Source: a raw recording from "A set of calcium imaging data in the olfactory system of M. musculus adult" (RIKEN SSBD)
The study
In vivo two-photon GCaMP imaging of the adult mouse olfactory system (sensory neurons, their axon terminals in glomeruli, and mitral/tufted cells), comparing activity during nasal airflow and during odors at several dilutions.

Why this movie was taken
It is one trial of a concentration series that also has octylamine 1:2700, 'Pna' (probably phenethylamine) 1:300 and 1:900, and a no-odor blank, to compare odors and dilutions. The odor here, octylamine 1:900, is inferred from the file label 'Oca900'. The mouse is tracheotomized, with artificial sniffing at one cycle per 0.6 s (inferred). GCaMP3 (brighter when calcium rises) is in mitral/tufted cells, probably their dendrites in glomeruli (inferred). Both panels show the same 509 x 24 µm strip, 0.66 µm per pixel. Top: fluorescence in gray. Bottom: dF/F against the mean of 37-42 s; black no change, red +30%, yellow +80%, white +150% or more, blue -25%, cyan -50%. The 377 frames, 0.106 s apart, each average 3 scans and cover 37.0-76.9 s of a 77 s recording. Stimulus times are unknown; no breathing trace, motion correction or bleaching correction.

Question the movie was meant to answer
Does mitral/tufted cell calcium change during the octylamine trial, and if so where in the strip, when and in which direction?

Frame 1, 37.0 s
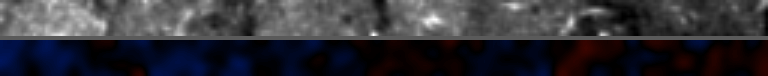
Mitral and tufted cells carry the olfactory bulb's output. Each sends a primary dendrite into one glomerulus, where terminals of sensory neurons sharing one odorant receptor release glutamate onto it, while periglomerular and short-axon cells inhibit or gate that input. Depolarization and spiking let calcium into the dendrites, so GCaMP3 brightens; inhibition of ongoing firing can dim it. Since nasal airflow alone can drive sensory neurons, artificial sniffing probably keeps these cells partly active before any odor. Octylamine, an amine, should excite only glomeruli whose receptors bind it, and lateral inhibition could lower calcium in others.

The strip probably crosses several glomeruli: mottled, GCaMP-rich neuropil, brightest at one end, is interrupted by dark gaps that may be vessels or unlabelled cell bodies and borders. The dendrites now seem to be at rest, or in ordinary sniff-driven activity. Calcium sits slightly below the 37-42 s mean in the bright neuropil and slightly above it in patches toward the opposite end, the strongest beside a dark, curved structure where slight tissue movement could also change the signal. These weak, patchy deviations lie within the reference period itself, so they show no odor response; one frame cannot separate sniff-phase fluctuations from noise.

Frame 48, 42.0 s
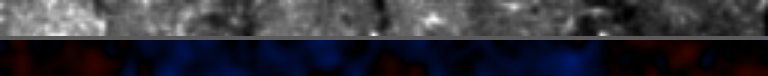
The mitral/tufted dendrites are being driven rhythmically by the artificial sniffs, with no sustained rise or fall. In the brightest neuropil GCaMP3 swings by about 11% of baseline every 0.60 s, the inferred sniff cycle. Its neighbour across the dark border and the neuropil around the bright mid-strip spot swing by about 7%, the neuropil between those two by about 4%, and the dimmest end by only 2%.

Each sniff probably excites sensory neurons mechanically, and their terminals then pass a pulse of glutamate to the dendrites. In rats, clean air drawn through the nose likewise gives the bulb a respiratory rhythm that is absent without nasal flow (PMC3027679). Pulse size differs between neighbouring regions and timing is staggered by up to about 0.08 s, so whole-strip brightness changes cannot explain it; the tissue does not move measurably. These regions are probably glomeruli whose receptors differ in sensitivity to airflow.

The neighbour also makes a brief extra rise, to about 11% near 39.1 s, that the brightest neuropil does not share, probably spontaneous firing or input of its own. Nothing here indicates an octylamine response.

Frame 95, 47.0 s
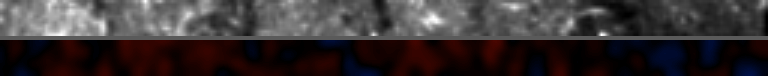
The mitral/tufted dendrites keep following the sniffs, with no sign yet of an octylamine response. In the brightest neuropil GCaMP3 still rises and falls by about 12% every 0.60 s, and the region around the bright mid-strip spot by about 7%, so the airflow drive is steady and the sensory input shows no fatigue over these sniffs. The dimmest neuropil barely pulses and stays within a few percent of baseline; its receptor is probably weakly sensitive to airflow, or its dendrites are held quiet.

The neighbour across the dark border pulses too, but around a slower, irregular wander, averaging about 3% below its earlier level and returning to baseline near 45-46 s. Because the brightest neuropil does not share that wander, the two probably belong to glomeruli with different spontaneous input or local inhibition. The broad dip near 46.1 s and the widespread rise near 47.0 s are successive trough and peak phases of sniff pulses shared along the strip. Neither is an odor response.

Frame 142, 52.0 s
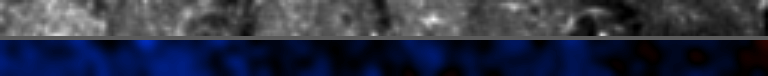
The mitral/tufted dendrites still pulse with each sniff, and no sustained change could be called an octylamine response. In the brightest neuropil the 0.60 s swing remains about 11%, in its neighbour 7-9%, and around the bright mid-strip spot about 5-6%. The lows and the high at 51.1 s are therefore phases of one rhythm, and the widespread dips are troughs shared by glomeruli with similar airflow drive. The dimmest end stays flat because airflow hardly drives it.

Under the pulses, average GCaMP3 in most airflow-driven neuropil sags to about 2-4% below baseline. In the brightest neuropil and its neighbour a similar slow sag appears in the no-odor trial, so it needs no odor-evoked inhibition; slight bleaching or slowly weakening airflow drive could produce it. Since the pulses keep nearly their full height, the sensory input itself has not been suppressed.

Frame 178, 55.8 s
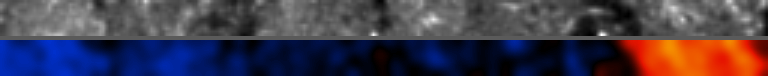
The mitral/tufted dendrites in the dimmest neuropil, beyond the dark curved structure, are now strongly excited, probably the start of the octylamine response. They stay at baseline until about 55.6 s, GCaMP3 is up about 10% at 55.7 s, and by 55.8 s it is up about 35-55% across some 90 µm. The tissue landmarks hold still, so movement does not explain it. The sharp edges and width suggest one glomerulus, since mouse glomeruli have a median effective diameter of about 78 µm (PMC12686850). If its receptor binds the amine, its sensory terminals release glutamate and its dendrites depolarize and admit calcium together. Odor onset is unknown, so one sample cannot yet show whether the rise will last.

The other neuropil is not recruited. It pulses with each sniff until about 55.3 s, when the brightest neuropil begins a fall to about 16% below baseline, deeper than the 10% troughs just before. The no-odor trial instead shows a brief extra rise near 55.5 s, so a delivery switch probably disturbs airflow then, but this deeper fall points to odor-linked suppression.

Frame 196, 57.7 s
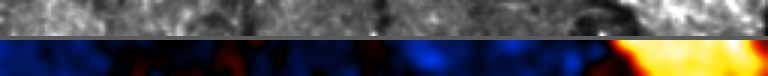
The octylamine-responsive dendrites reach peak excitation and stay strongly excited. Average GCaMP3 climbs from about 43% above baseline at 55.8 s to 86% by 56.1 s and 110% by 56.5 s, then begins to ease, to about 97% by 57.7 s. A sniff rhythm rides on this level, with swings of about 10%: each odor-laden sniff probably renews glutamate release before calcium and GCaMP3 have decayed. The slight easing may reflect receptor adaptation or local inhibition.

The active territory keeps sharp, stable edges, which supports a single glomerulus rather than excitation spreading to neighbours. Some strands within it rise more than others.

Elsewhere, airflow-driven activity is being suppressed. The brightest neuropil averages about 13% below baseline and its sniff pulses shrink from 11% to about 7%. Around the bright mid-strip spot they fall from about 7% to 2-3%, and the spot itself drops by about 20%. In the no-odor trial, pulses around that spot remain about 7% at the same time. Loss of pulses is hard to attribute to bleaching or focus, so lateral inhibition is likely, though octylamine could also reduce sensory neurons' airflow response.

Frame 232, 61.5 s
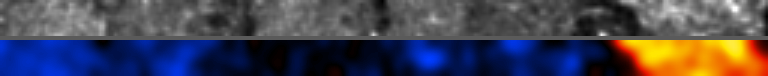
The octylamine-responsive mitral/tufted dendrites remain excited, but their response wanes steadily. Average GCaMP3 falls from about 97% above baseline near 57.7 s to 84% at 59 s and about 63% by 61.5 s, while the swing with each sniff grows to about 15%. Those pulses show that GCaMP3 here can follow changes within a few tenths of a second, so the slow decline reports a weakening drive rather than a sluggish sensor. Every sniff still delivers input. Receptor adaptation, presynaptic inhibition of the sensory terminals or local inhibition could each lower the average, and deeper decay between sniffs would enlarge the pulses. The decline is strongest along one side, so dendrites sharing this glomerulus probably differ in drive or inhibition, while the territory's edges stay fixed.

Outside it, suppression deepens in the sniff rhythm. Around the bright mid-strip spot the pulses nearly vanish, from about 7% before the response to under 1%, with calcium about 11% below baseline. The brightest neuropil, about 14% low, keeps pulses of only 4-5%. In the no-odor trial both regions still pulse by 7-9%, so this loss accompanies the odor. Lateral inhibition fits, though a direct effect on sensory neurons is possible.

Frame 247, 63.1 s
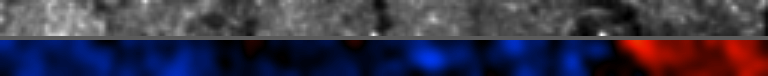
The octylamine-responsive dendrites are now losing their excitation quickly. After a last sniff pulse near 61.9 s, average GCaMP3 falls from about 58% above baseline to 29% by 62.4 s and 16% by 62.8 s, where it levels off. It halves in 0.4-0.5 s, much faster than the earlier waning, so glutamate drive has probably dropped sharply as odor delivery ended. The response to octylamine 1:2700 in this same territory collapses at the same recording time, which fits a shared delivery schedule better than adaptation. The whole territory falls within its fixed edges, but dendrites beside the dark curved structure keep more calcium, about 25%.

The brightest neuropil continues to pulse every 0.60 s, by about 6%, so sniffing continues and loss of airflow does not explain the decline. Around the bright mid-strip spot, calcium stays about 11-12% low and the sniff pulses remain nearly absent, whereas in the no-odor trial this region returns to baseline and pulses fully. The suppression therefore outlasts the main excitation, as slow inhibition or lingering odor could make it; bleaching would not erase the rhythm.

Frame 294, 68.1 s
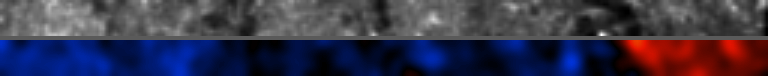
The octylamine-responsive mitral/tufted dendrites have stopped losing calcium and hold a weak residual excitation. Average GCaMP3 stays near 15% above baseline for five seconds, with scarcely any sniff pulse. That is far longer than the sub-second collapse just before, so some calcium entry probably persists. Odor lingering in the mucus or persistent local firing could sustain it. Dendrites beside the dark curved structure stay highest, at about 25%, and the far edge lowest, at about 10%, perhaps because residual drive is uneven.

Outside the territory, suppression lifts slowly. Around the bright mid-strip spot, calcium recovers from about 11% to 8% below baseline and sniff pulses return from about 1% to 3-4%, still well short of the roughly 10% in the no-odor trial. The brightest neuropil pulses by 6-7% around a mean 13% low. Its neighbour now sits about 9-13% low with pulses of only 2-3%, whereas without odor it is about 5% low and pulses by about 6%. A steadily bleaching or defocused sensor would not regain its rhythm, so a lasting odor-linked inhibition or weakened sensory input is more likely, with slow dimming contributing.

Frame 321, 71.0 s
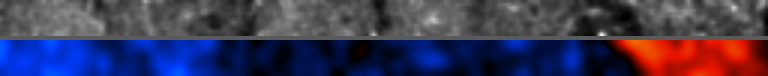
The glomeruli lose their sniff drive, and the octylamine-responsive dendrites start to rise again. Until about 70.3 s the brightest neuropil pulses every 0.60 s, and around the bright mid-strip spot the rhythm has recovered to about 5%. After a last pulse the rhythm stops: by 71.0 s GCaMP3 is about 22% below baseline in the brightest neuropil, 13% in its neighbour and 9% around the spot. The no-odor trial loses its pulses and falls in the same way at the same time, so nasal airflow has almost certainly stopped; neither odor-evoked inhibition nor bleaching is needed. Airflow had been holding calcium up in these dendrites. Mid-strip neuropil, weakly driven by airflow, barely changes, which also excludes a dimmer laser.

The responsive dendrites move the other way. They stay near 16% above baseline to 70.3 s, begin climbing by 70.5 s and reach about 27% by 71.0 s, with nearly 40% beside the dark curved structure. Leftover calcium can only fall, so calcium entry must be increasing. With sniffs no longer sweeping the nose, lingering octylamine may accumulate around the cilia; release from airflow-driven inhibition is another possibility.

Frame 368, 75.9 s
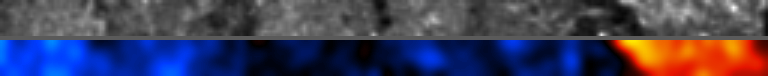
The octylamine-responsive mitral/tufted dendrites are being excited again, more slowly than at first and without sniffs. Average GCaMP3 climbs from about 27% above baseline at 71.0 s to 37% by 72.7 s and 43% by 75.5 s, while dendrites beside the dark curved structure average about 60-65%. No 0.60 s rhythm remains anywhere in the strip.

The first rise took well under a second, whereas this one builds over seconds from the moment the sniff pulses stopped, so an abrupt new odor pulse is unlikely. The octylamine 1:2700 trial shows the same late rise, while in the no-odor and 'Pna' trials this territory falls instead. Both octylamine exposure and the loss of airflow therefore seem to be needed. Octylamine held in the mucus or nasal cavity, no longer diluted by clean sniffs, could drive its receptor harder; loss of airflow-driven inhibition from other glomeruli could also release these dendrites. The far edge stays weakest, so drive remains uneven.

The brightest neuropil stays flat at about 25% below baseline and its neighbour at about 14%. They remain at the same low level without odor, so they have lost airflow drive rather than being newly inhibited by the responsive glomerulus.

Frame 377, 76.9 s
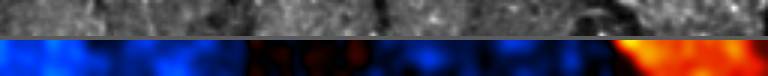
The octylamine-responsive mitral/tufted dendrites stay excited to the end of the recording, so this trial does not show their return to rest. GCaMP3 holds at about 35-55% above baseline across most of the territory, averaging about 42%, and near 60% beside the dark curved structure, with no sniff pulse. Calcium entry and removal are probably near balance. Octylamine lingering in still nasal air, or persistent firing freed from airflow-driven inhibition, could sustain this.

Mid-strip neuropil drifts from just below to around baseline, within ordinary fluctuation. The brightest neuropil stays about 25% low and its neighbour about 14%, both steady, as expected for glomeruli that have lost their airflow drive.

Overall, one sharply bounded glomerulus-like territory responds, rising near 55.7 s, collapsing after 61.9 s and rising again once sniff pulses stop near 70.4 s. The no-odor trial shows neither rise and the octylamine 1:2700 trial shows both, which ties them to octylamine, although the stimulus times themselves remain inferred.

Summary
Mitral and tufted cells carry the bulb's output, each through a primary dendrite in one glomerulus. Glutamate from sensory terminals sharing one receptor raises dendritic calcium there, while local interneurons limit or suppress it. From 37 to about 55.3 s, dendrites along most of the strip pulsed with every 0.60 s artificial sniff, by about 11% in the brightest neuropil and only 2% at the dimmest end. At 55.7 s one sharply bounded, roughly 90 µm territory at that dim end was strongly excited. Its average GCaMP3 reached 110% above baseline by 56.5 s, pulsed with the sniffs, waned to about 63% by 61.5 s, then collapsed to 16% by 62.8 s and stayed there. Meanwhile other neuropil lost much of its sniff rhythm and average calcium, recovering only slowly. At about 70.4 s the sniff pulses stopped and airflow-driven neuropil fell, to about 25% below baseline at the brightest end, as it also did without odor. The responsive territory instead rose again, to about 42%, and was still raised at 76.9 s. Excitation never spread into its neighbours.

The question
Yes: calcium changes, upward, in one glomerulus-like territory beyond the curved structure. It is near baseline at 52.0 s and 55.1 s, strongly raised from 55.8 s to about 61.9 s (see 56.3 and 61.5 s), weakly raised at 68.1 s and raised again from about 70.5 s to the end (76.9 s). Landmarks shift by less than about 0.5 µm, so movement is not the cause. The octylamine 1:2700 trial repeats the rise, collapse and late rise, while the no-odor trial shows none of them, which supports an octylamine response. Calcium also decreases elsewhere: from about 55.4 s the airflow-driven neuropil loses sniff pulses, most completely around the bright mid-strip spot (see 59.7 s), far more than without odor. The larger fall after 70.4 s (see 71.0 and 76.9 s) is loss of airflow drive, not an odor effect. Stimulus times remain inferred.

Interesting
1. The responsive dendrites rise again just as sniffing appears to stop. Lingering octylamine no longer swept away by clean air, or loss of airflow-driven inhibition, could explain it. The timing is certain and repeats at 1:2700, where the residual signal before 70 s pulses roughly opposite to the airflow-driven neuropil, as washout by each sniff would predict. The cause is not certain. Stop and restart airflow at different delays after the odor, and image sensory terminals in the same glomerulus to see whether input rises too.

2. During the response, neighbouring neuropil loses its sniff rhythm, and around the mid-strip spot the pulses fall from about 7% to under 1% and stay weak for several seconds after the collapse. In awake mice, odors likewise excite some mitral/tufted glomeruli and suppress others in the same field (PMC11908152). I am confident of the suppression but not of its site: lateral inhibition in the bulb or reduced sensory input. Image sensory terminals in the same glomeruli, then block GABA receptors locally.

3. Dendrites beside the curved structure keep more calcium during the residue (about 25% against 15%) and stay highest in the late rise, while the far edge stays weakest. Cells sharing one glomerulus may differ in drive or inhibition, perhaps tufted versus mitral. I am moderately sure of the pattern, less of its meaning. Image sparsely labelled, identified cells through several focal planes.

